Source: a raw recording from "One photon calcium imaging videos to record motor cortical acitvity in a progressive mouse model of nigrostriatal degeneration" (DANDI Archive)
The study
The authors image primary motor cortex (M1) repeatedly in MitoPark mice, which gradually lose nigrostriatal dopamine neurons, and in controls, during a reach-to-grasp task. They ask how cortical activity and skilled movement relate to declining striatal dopamine.

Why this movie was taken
It is one of many longitudinal recordings, not chosen for its content. This is control mouse ncb1790 at the 18-week age point, freely moving; no reach times are given. Virally delivered CaMKII-GCaMP6f labels excitatory neurons, listed as layer 5 intratelencephalic (IT) cells, and brightens when calcium rises. A head-mounted one-photon microscope views them from the side through a prism lens at 20 Hz. Left: fluorescence with out-of-focus glow; any blood vessels look dark. Right: same field, local dF/F minus its 25 px blur, zeroed at each pixel's 25th percentile, from -0.2% (black) to +3.0% (white); field-wide changes are removed, and vessel edges can show with motion or width changes. Excerpt of 59.45 s from a longer session; 171 frames, each averaging 7 raw frames (about 0.35 s), so fast events are blurred. No motion or bleaching correction. Scale not recorded; view may be rotated or mirrored.

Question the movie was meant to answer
Which local spots in this M1 field change in brightness during the minute, when, and where?

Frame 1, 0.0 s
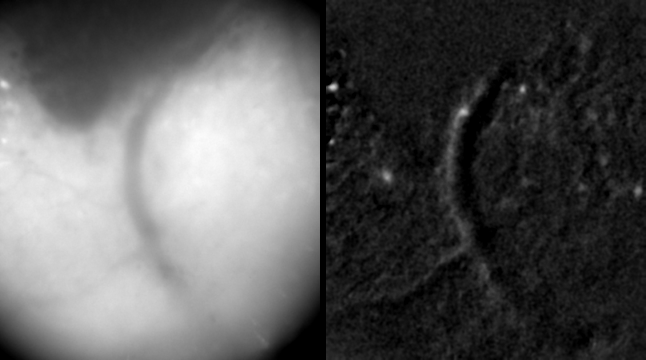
Excitatory neurons of motor cortex, listed as layer 5 IT cells, carry GCaMP6f here. IT cells project within the cortex and to the striatum on both sides. When one fires, calcium enters through voltage-gated channels, binds the sensor's calmodulin and brightens the cell; clearance then dims it over several hundred milliseconds, so each frame pools spikes rather than resolving them. In the mouse, dopamine acts on these circuits both in the striatum and through a sparser cortical input. This control animal, with its dopamine neurons presumably intact, shows the activity against which MitoPark decline is judged.

At this moment the population looks sparsely active. A few compact spots stand above their own low baseline: one across the vessel from its upper stretch, one in the tissue on the vessel's other side and one near the far field edge. They are probably somata or thick dendrites with raised calcium, though a single frame cannot show whether they are rising or falling. Most labelled tissue is quiet locally, and its broad glow mixes many out-of-focus cells and processes.

A large blood vessel crosses the field, absorbing light, with a thinner branch joining it. Its paired bright and dark flanks suggest that the tissue has shifted sideways from its usual position, so the bright point on its wall is doubtful as a cell.

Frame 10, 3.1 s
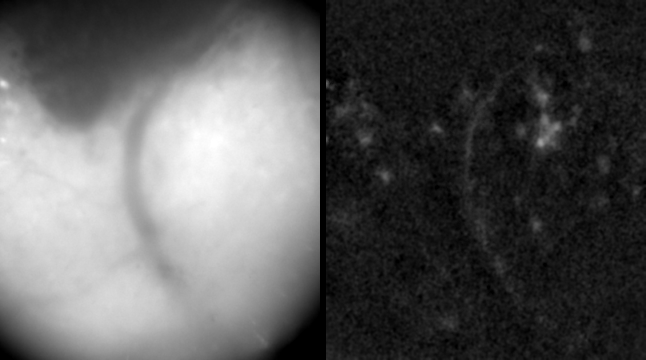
Excitatory neurons are taking turns: separate small groups gain and lose calcium within a second or two of each other. Across the vessel, two neighbouring spots peak near 1.0-1.4 s, and at 0.7-1.0 s a thin line joins them to a third, deeper in the field. The three could be separate cells or one neuron with a calcium-filled dendrite. A pair farther out brightens at about the same time, lingers to 2.1 s, then fades. By 2.8 s a tight cluster next to the first group has risen and is brighter still at 3.1 s, when weaker spots also appear on both sides. The isolated near-side cell stays raised, suggesting sustained or repeated firing.

The cluster is probably neighbouring cells sharing input, though branches of one neuron could look similar. It rises while the vessel's paired flanks are nearly absent, so sideways shift does not explain it. Those flanks vanish at 1.4 s, return by 1.8 s and vanish again, supporting back-and-forth tissue motion. The point on the vessel's near wall lost about a third of its brightness by 0.7 s while the flank around it held steady, so a brief calcium signal there is more plausible than I allowed.

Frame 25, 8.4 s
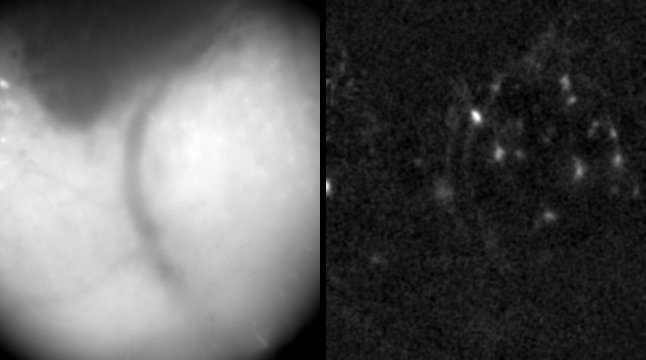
The active ensemble turns over: one group of excitatory neurons winds down, and after a brief lull a different, more scattered group takes its place. The tight cluster across the vessel stays bright through 4.9 s, breaks into weaker spots by 5.6 s and is nearly gone by 7.7 s, while a near-side cell flares briefly around 4.5 s. The cluster's three seconds or more of raised calcium outlast a single GCaMP6f transient, so its cells probably fired repeatedly. Activity is low at 6.6 s. Then a cell cut off by the near-side margin of the field ignites, together with an outer cell across the vessel; the margin cell is the brightest of all by 7.3-7.7 s. By 8.4 s many more stand out across the vessel while the former cluster is quiet. Such near-synchrony suggests shared input, perhaps linked to movement, but behaviour is not recorded here.

A spot on the vessel's far wall climbs from 7.3 s and is the brightest in the field at 8.4 s, just as the vessel's flanks are faint. That favours a calcium rise in a cell or process beside the vessel. It lies on the wall opposite the point seen at 0.0 s, so it is a different source. The strong flanks at 4.2 and 5.6 s instead fit tissue displacement.

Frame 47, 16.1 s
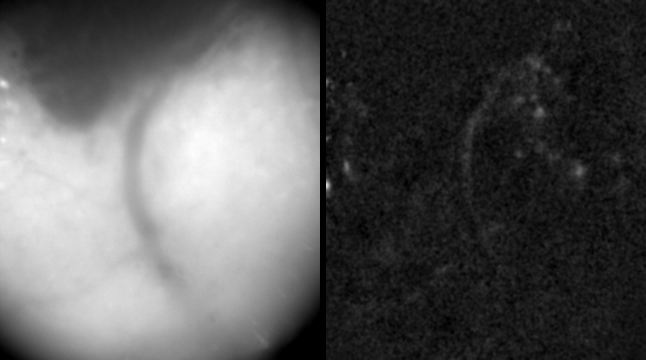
The excitatory population falls nearly quiet and then re-engages, partly with the same neurons. The scattered ensemble fades from 8.4 s to a low near 10.8 s. The spot on the vessel's far wall declines over more than two seconds, like a decaying or weakly sustained calcium signal, and the cell at the near-side margin dims without quite reaching baseline. That margin cell is the first to recover, from 11.2 s, and is the brightest source from 11.5 to 13.6 s. By 12.2 s others have joined: a spot beyond the vessel's upper end, a small intense one across the vessel, and a pair farther out that partly overlaps the earlier ensemble. By 13.6 s the intense one is almost gone and activity has moved to an inner group, which is itself weak by 16.1 s as the margin cell rises again.

One spot across the vessel stays detectable throughout, strengthening at 8.4 and again at 13.6 s, so this cell probably takes part in both episodes. One of the outer pair does the same, and its rises and falls follow the margin cell's although they sit on opposite sides of the field. Recurrent IT connections or common thalamic input could produce such partial re-recruitment.

At 14.7 s the vessel, its branch and the surrounding texture all gain paired edges: the tissue shifted, perhaps as the animal moved. The inner spots were already bright beforehand, so that shift did not create them.

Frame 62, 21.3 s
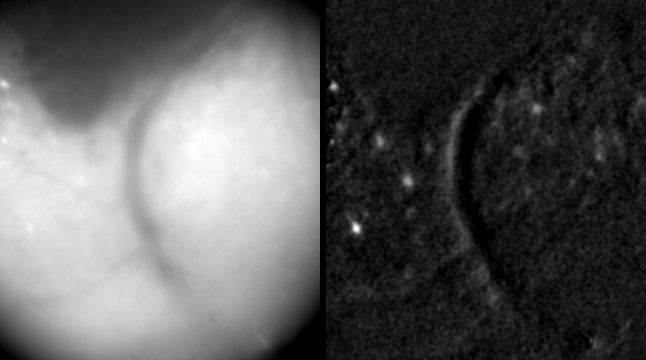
Activity passes from excitatory neurons across the vessel to a different set on the near side. The waning inner group rallies at 16.8 s as a scatter of compact spots, while the cell at the near-side margin is raised again and runs down by about 20 s. By 17.8 s calcium is higher in cells toward the field's upper border and in a small cluster farther out; both stay raised at 18.9 s, then fade. On the near side, single spots appear briefly at different places from 17.8 to 20.3 s, so these are probably different cells or processes rather than one neuron firing on. By 21.0 s three others stand out together and remain at 21.3 s, the strongest visible even through the raw glow.

That strongest spot was rising by 19.6 s and intense by 20.6 s, and all three were bright at 21.0 s, when the vessel's flanks were weak. The sideways tissue shift at 21.3 s therefore did not create them. The handover could reflect shifting input to separate IT subnetworks, perhaps during movement. Only a few cells take part at once, and most labelled tissue stays locally quiet.

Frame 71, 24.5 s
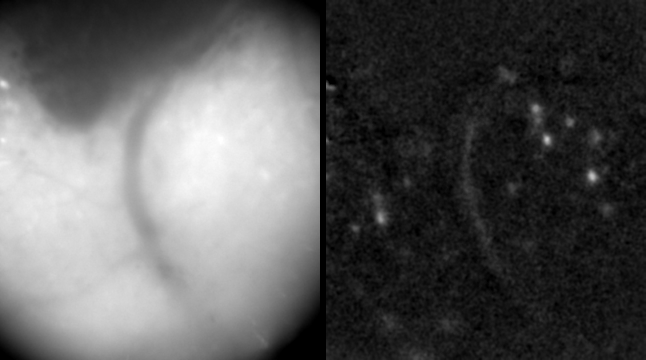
Activity swings back across the vessel while the near-side excitatory neurons wind down, though the handover is incomplete. The strongest near-side cell dims steadily, losing half its brightness in about two seconds and holding only about a quarter of its peak by 24.5 s. That is longer than one brief GCaMP6f transient would need, so it probably kept firing at a falling rate. Beside it, a second spot climbs from 23.4 s and is the brightest on that side by 24.5 s, elongated as if it includes a process or a second cell.

Across the vessel, neighbours also trade places: an outer cell bright from 23.1 to 23.8 s weakens as the one next to it, faint at 23.4 s, becomes intense. An inner spot builds over the same second and another joins it. Such staggered turns fit overlapping IT subnetworks, though behaviour remains unknown.

The vessel's flanks surge again at 23.1 s, but these gains peak after they weaken, favouring calcium over tissue shift. The middle near-side spot stays raised to 24.5 s as the flanks come and go, as expected of a neural signal.

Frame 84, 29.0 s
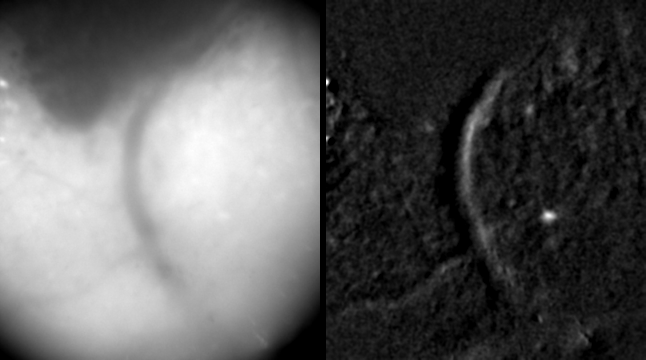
The active ensemble turns over again, and calcium ends up concentrated in one excitatory neuron across the vessel. The group raised at 24.5 s fades over about a second, along with the near-side cells. By 25.9 s calcium is rising in a different, scattered set: a cell near the upper border, one farther out, a lower pair and a near-side cell close to the vessel. That near-side cell peaks around 26.6 s and then declines slowly. An inner cell follows at 27.6 s, beside one active at 24.5 s, and wanes by 29.0 s.

Within the lower pair, one member drops out while the other stays raised for about three seconds and is brightest at 29.0 s. It probably fires repeatedly while its neighbours fall silent, perhaps under persistent input.

The vessel's dark flank switches sides between 27.6 and 29.0 s, suggesting opposite tissue shifts. The second is strong enough to hide weak cells or exaggerate the lower cell's final gain, but not to explain its earlier rise.

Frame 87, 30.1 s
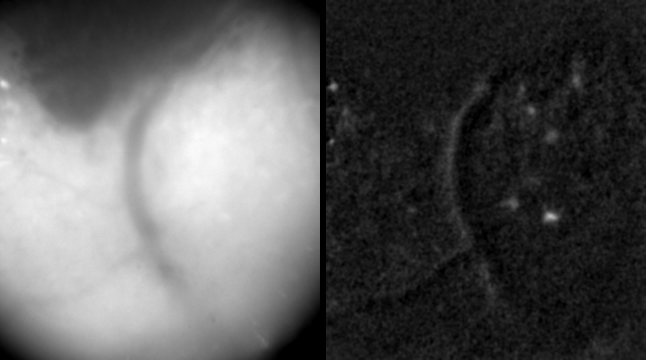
One excitatory neuron keeps its calcium high while a few others across the vessel begin to join it. The lower cell remains the brightest spot throughout, dimming by about a quarter by 30.1 s, so its raised calcium now spans about four seconds. GCaMP6f would have decayed well within that time after a single burst, so the cell is probably still firing repeatedly, under continuing input or recurrent excitation. It stays bright as the vessel's flanks collapse, so tissue shift contributed less to its 29.0 s brightness than I allowed.

Between it and the vessel, an inner cell climbs steadily from faint at 29.4 s to distinct at 30.1 s, with a faint extension that may be a process. Higher up, a diffuse spot sharpens beside one that has persisted weakly, and a cell near the upper border stays modestly active. The flanks reverse weakly at 30.1 s, so the upper gains are less secure than the inner cell's gradual rise.

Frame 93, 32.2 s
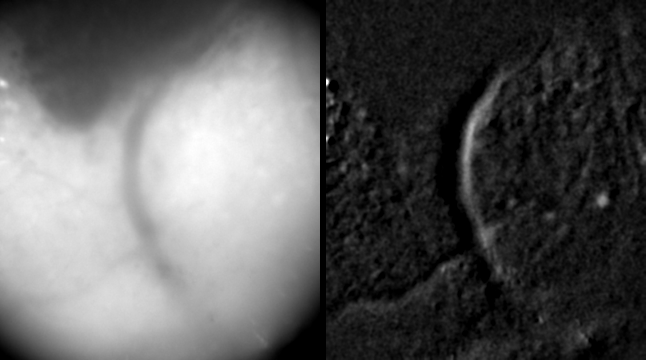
The persistent neuron's calcium finally runs down as excitatory cells farther from the vessel take over in turn. It dims gradually from 30.1 s and is faint by 32.2 s, about six seconds after it first rose, which suggests slowing spikes rather than an abrupt stop. One outward neighbour appears at 30.4 s and peaks at 30.8 s; the next, weak until then, surges to become the brightest cell at 31.5 s and is still raised at 32.2 s. Two upper neighbours also trade dominance between 30.4 and 30.8 s. The vessel's flanks are faintest at 30.8-31.1 s, so these handovers are probably neural. Staggered shared input would explain them as well as one cell driving the next.

By 31.5 s recruitment is broader, with cells near the upper border and a small near-side spot active. The inner cell nearly disappears at 30.8 s and returns at 31.1 s, so its earlier climb was only transient. At 32.2 s a strong tissue shift, perhaps from movement, leaves the fate of the weaker cells uncertain.

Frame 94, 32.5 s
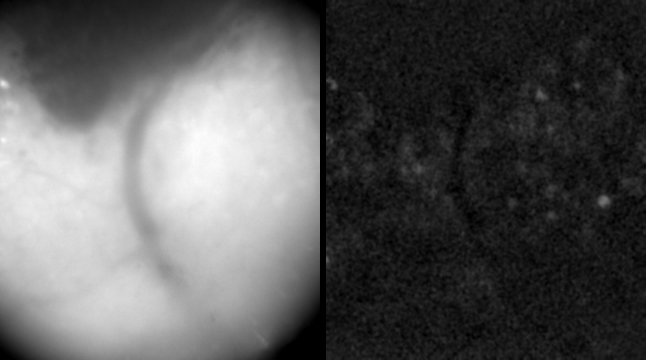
Within a third of a second the tissue settles back near its usual position, and the same sparse ensemble of excitatory neurons emerges from the shift. The outer cell that took over at 31.5 s is still the brightest, only modestly dimmer and now compact and round. Its calcium has therefore stayed raised for at least a second, probably through several spikes, and its signal survives with the vessel's bright flank gone, so displacement did not create it.

The weaker cells I left uncertain at 32.2 s are partly resolved. The inner cell and the formerly persistent lower cell both remain faintly raised, so the latter's run-down is not quite complete. Two cells near the upper border and a near-side spot also stand out. Because the shift could have masked them, their clearer appearance need not mean new firing. The rapid recoil fits brief brain motion, perhaps from a movement, rather than slow vessel dilation.

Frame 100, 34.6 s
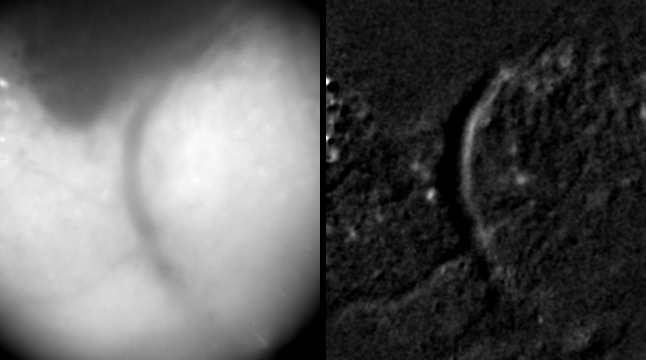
Activity crosses back to the near side of the vessel as excitatory neurons on the far side fall quiet. The outer cell fades by 32.9 s while a neighbour beyond it and a cell near the upper border peak briefly; most of this group is weak by 33.6 s. Meanwhile two adjacent near-side spots build from 33.2 s to a joint peak near 33.9 s. They then separate: the elongated upper one dims, while the compact lower one stays bright to 34.6 s, probably reflecting shared input followed by different spiking.

Across the vessel, a short chain of spots emerges by 33.9 s, and its lower end dominates by 34.6 s. It could be stacked somata or part of a dendrite, which a side view could expose lengthwise.

The vessel's flanks, weak at 33.9 s, become strong at 34.3–34.6 s, with polarity opposite to 33.2–33.6 s. Tissue has therefore shifted the other way, making late dimming and gains near the upper border uncertain, but both near-side spots and the chain preceded this shift.

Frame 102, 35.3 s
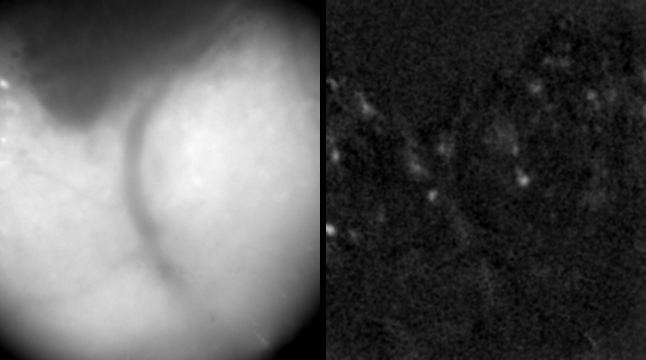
Excitatory neurons on both sides of the vessel are now active together, so the earlier move toward the near side has become wider co-recruitment. As the vessel's flanks fade, the chain's lower end across the vessel stays bright, so its calcium rise does not depend on tissue shift. The compact near-side cell holds to 35.0 s and then dims, about two seconds after it first rose, suggesting its firing is slowing.

Farther out on the near side, a cell at the field edge becomes the brightest there by 35.3 s, and another near the tissue border rises from faint to distinct with a tapering extension, probably a process. The spot beside the vessel is less certain, since the dark flank could have hidden it.

The elongated near-side cell reappears clearly, so its late dimming was probably partly displacement. Near the upper border, the gain I doubted shrinks with the flanks, while two other cells stay raised, probably reflecting real activity.

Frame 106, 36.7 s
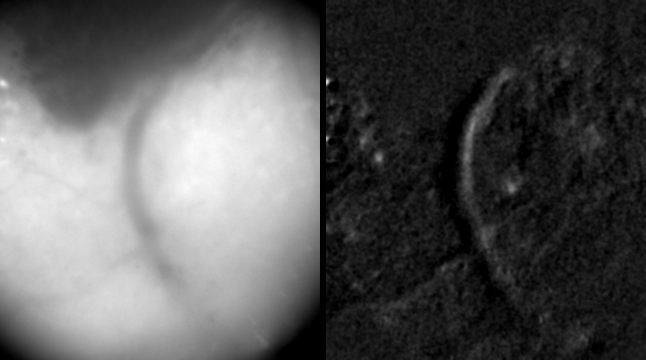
The joint ensemble winds down on both sides of the vessel within about a second, and by 36.7 s two different spots have taken over. On the near side, the compact cell, the elongated cell, the cell with the tapering extension and the field-edge cell all dim progressively through 36.4 s. The chain's lower end across the vessel fades with them. Their shared decline fits GCaMP6f decay after common input weakens or spiking slows.

At 36.4 s another near-side cell flares, at the same site as a brief near-side spot near 18.9 s, and is the brightest there by 36.7 s. Its return after more than 17 seconds suggests that IT cells rejoin the activity intermittently. Across the vessel, a spot just beside the chain's lower end also emerges and strengthens. Both lie much farther from the fading spots than the tissue moves, since its shifts stay below a spot's width, so these are probably other cells or processes rather than old spots displaced.

The vessel's flanks reverse and surge at 36.7 s, so strong tissue motion may exaggerate both final gains and hide weaker cells, but it did not cause the earlier fading.

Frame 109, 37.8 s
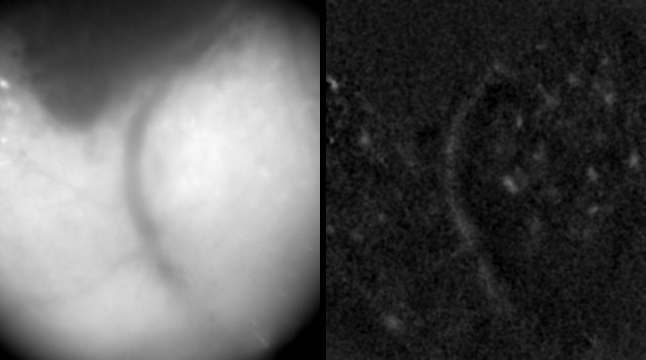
A broad but brief co-recruitment spreads among excitatory neurons across the vessel. As the tissue settles back, the inner spot beside the chain's lower end stays bright, peaks at 37.4 s as an elongated body and is still strong at 37.8 s. Its calcium rise is therefore probably neural, sustained by repeated spikes. Outer cells join from 37.1 s, and by 37.4 s several separate spots, including some toward the upper border, are raised together. Most then dim by 37.8 s and one between the inner and outer groups nearly vanishes, which suggests a short common input rather than prolonged firing. A small new spot higher up appears only at 37.8 s.

On the near side, the cell that led at 36.7 s yields to its upper neighbour at 37.1 s, and both then fade. A lower near-side pair narrows to one spot, strongest at 37.8 s.

The vessel's flanks are weakest at 37.4 s, when the ensemble is clearest, so motion did not create it. They return reversed at 37.8 s, making the newest small gains less secure.

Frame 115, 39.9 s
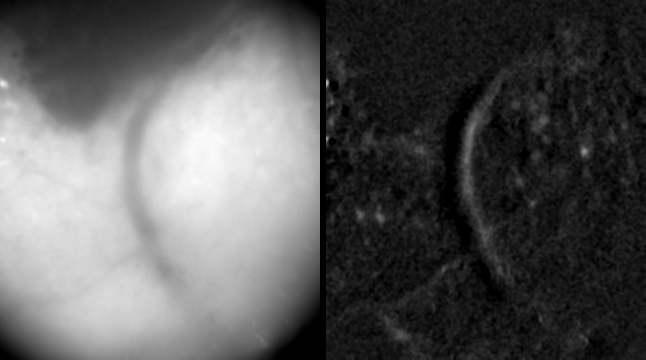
Activity passes from the inner cell to small groups of excitatory neurons on both sides of the vessel, then narrows to one outer cell. The inner cell stays raised at 38.1 s, when a small near-side spot flashes, then fades over the next second as its spiking presumably slows. An elongated upper spot across the vessel rises at 38.5 s, is strong at 38.8 s and then dims; it could be two stacked cells or a soma with its dendrite.

Two neighbouring near-side spots become bright together at 38.8 s, hold to 39.2 s and weaken together. Such matched timing suggests common input. Branches of one neuron could do the same, but one of these spots was bright at 24.5 s while the other stayed at baseline, which favours two cells. Farther out across the vessel, a faint cell strengthens at 39.2 s and leads from 39.5 s, when a faint thin line rises from it toward the upper border, possibly a dendrite.

The vessel's flanks are weak at 39.2–39.5 s, supporting a neural origin for this handover. They surge reversed at 39.9 s, so the new streaks near them may be displacement. The small upper spot from 37.8 s did not clearly persist and remains doubtful.

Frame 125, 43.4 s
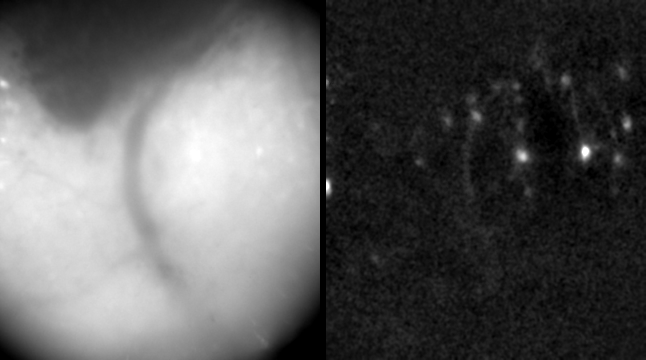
After a lull, excitatory neurons engage in the strongest co-recruitment so far, mostly across the vessel. The near-side pair and the outer cell weaken by 40.9 s. The outer cell then climbs again from 41.6 s, is intense by 42.3 s and stays so to 43.4 s, visible even through the raw glow, so it probably keeps firing repeatedly. The cell at the near-side margin reignites with it and is among the brightest sources by 43.4 s, so the recruitment spans both sides.

The thin, straight process running from the outer cell toward the upper border is faint at 41.6 s and clearer from 42.0 s. It is probably the apical dendrite, lit by calcium entry as spikes propagate back into it, although local dendritic spikes could contribute. If so, that border lies toward the pia.

Other cells join in stages: a group near the vessel's upper end by 42.7 s, then at 43.4 s an inner cell that surges after a weaker rise at 41.6 s, with outer neighbours and a few near-side spots. The vessel's flanks have nearly gone by then, so shared input explains this better than motion. The dark patch between the brightest cells is probably background subtraction, not inhibition.

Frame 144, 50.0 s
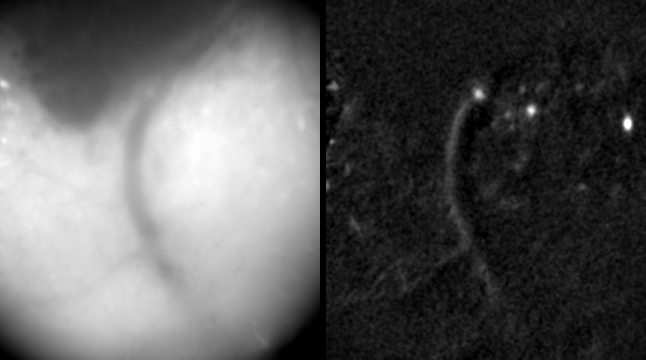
The strong co-recruitment first peaks, at 44.1-44.4 s, then collapses over about three seconds, leaving a far outer excitatory neuron as the main survivor. At 44.4 s the inner cell, a group near the upper border and the near-side margin cell are still bright while the earlier outer cell dims. By 45.5 s most are weakening, although a spot just below that outer cell briefly joins, and by 46.9 s little else stands out. The margin cell then revives, peaks near 47.9 s and runs down by 50.0 s.

The far outer cell, modest at 43.4 s, is intense from 44.4 to 50.0 s and visible through the raw glow. Its calcium far outlasts one GCaMP6f transient, so it probably keeps spiking under persistent input. A short process points from it toward the upper border, modestly supporting my guess that pia lies that way.

A cell near the vessel's upper end flares at 49.0 s; by 50.0 s two spots at other positions dominate there. From 49.0 s the vessel's near flank brightens while its far flank darkens, fitting a sideways tissue shift rather than narrowing, so the spot at its tip is less secure.

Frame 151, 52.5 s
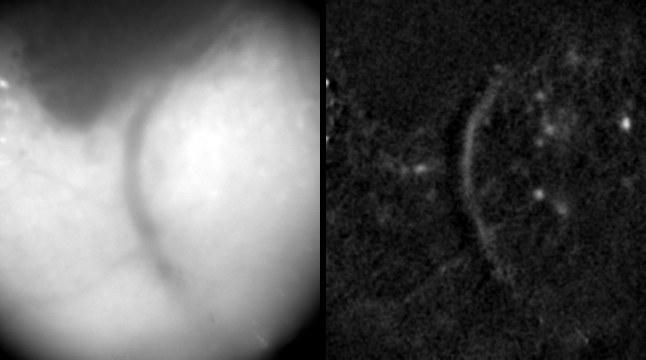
The long firing of the far outer neuron begins to run down as other excitatory neurons re-engage on both sides of the vessel. That cell stays intense to 51.1 s, then dims but remains raised at 52.5 s, so its spiking probably slows rather than stops. Meanwhile cells take short turns: two diffuse spots swell at 50.4 s, a near-side cell by the vessel peaks at 50.7 s, and another across it peaks near 51.4-51.8 s and is faint by 52.5 s, closer to brief bursts than sustained firing.

At 52.1 s a near-side pair and a lower pair across the vessel brighten almost together, suggesting shared input. The near-side pair is joined by a thin bridge, so it could be one cell and its process. The vessel's flanks are then faint, favouring calcium.

The spot at the vessel's tip faded while the flank strengthened, so it was probably neural after all. The flanks reverse at 52.5 s, which again fits tissue moving back and forth.

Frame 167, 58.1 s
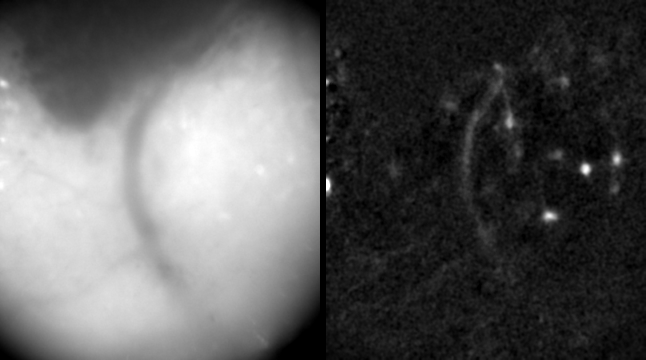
The excitatory population runs down to near quiet, then a group ignites across the vessel and at the near-side margin. The far outer neuron keeps dimming and is barely detectable by 55.3 s, ending its long activity gradually, as slowing spikes would. The margin cell flares at 53.5-53.9 s and decays by 56.0 s. Upper cells and two spots on the vessel wall are raised at 53.5-54.2 s and then fade. One wall spot is where the bright one stood at 8.4 s, and both fade before the strong tissue shift at 56.0 s, so they were probably calcium signals. That shift could hide weak cells, but the decline began earlier.

By 57.0 s a lower cell, an outer one and the margin cell have risen, with a faint neighbour farther out. All are much brighter by 58.1 s, suggesting repeated spikes under shared input. The group is not wholly new: the lower cell is the one that stayed raised from 26 to 32 s, and the neighbour again rises with the margin cell, as it did near 12 and 44 s.

Another cell, near the vessel's upper end, lights up with a thin process tapering toward the upper border. It is probably an apical dendrite carrying back-propagating spikes, adding modest support for pia on that side. The fainter extension below could be a basal process or a second cell.

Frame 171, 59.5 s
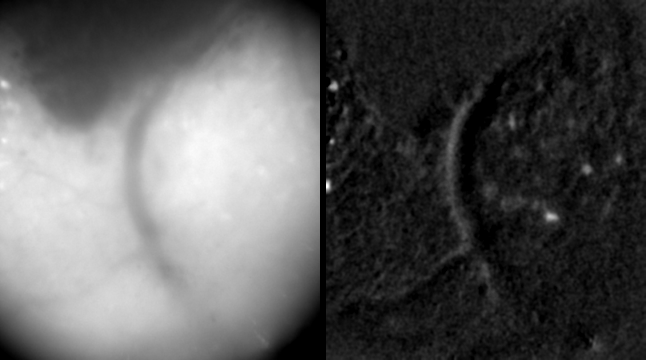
The newly ignited group of excitatory neurons is already splitting up: most of its cells run down while the lower one and the cell at the near-side margin keep their calcium high. The outer cell and its farther neighbour dim steadily from 58.4 s, as expected if spiking slows and GCaMP6f decays. The lower cell is still the brightest spot across the vessel at 59.5 s and the margin cell is brighter still, so both probably keep firing.

The cell near the vessel's upper end holds to 58.8 s, then fades, and its thin process has vanished by 59.1 s. Thin dendrites usually clear calcium faster than somata, but the vessel's flank weakens at the same moment, so displacement may contribute. The extension below it becomes a separate small spot, favouring a second cell over a basal process.

Between the lower cell and the vessel, a faint band of diffuse spots emerges from 58.4 s and is clearest at 59.1 s, when the flanks are weak. It probably reflects weakly active or out-of-focus neighbours, or a process of that cell. The strong reversed flanks at 59.5 s make the final dimming less certain.

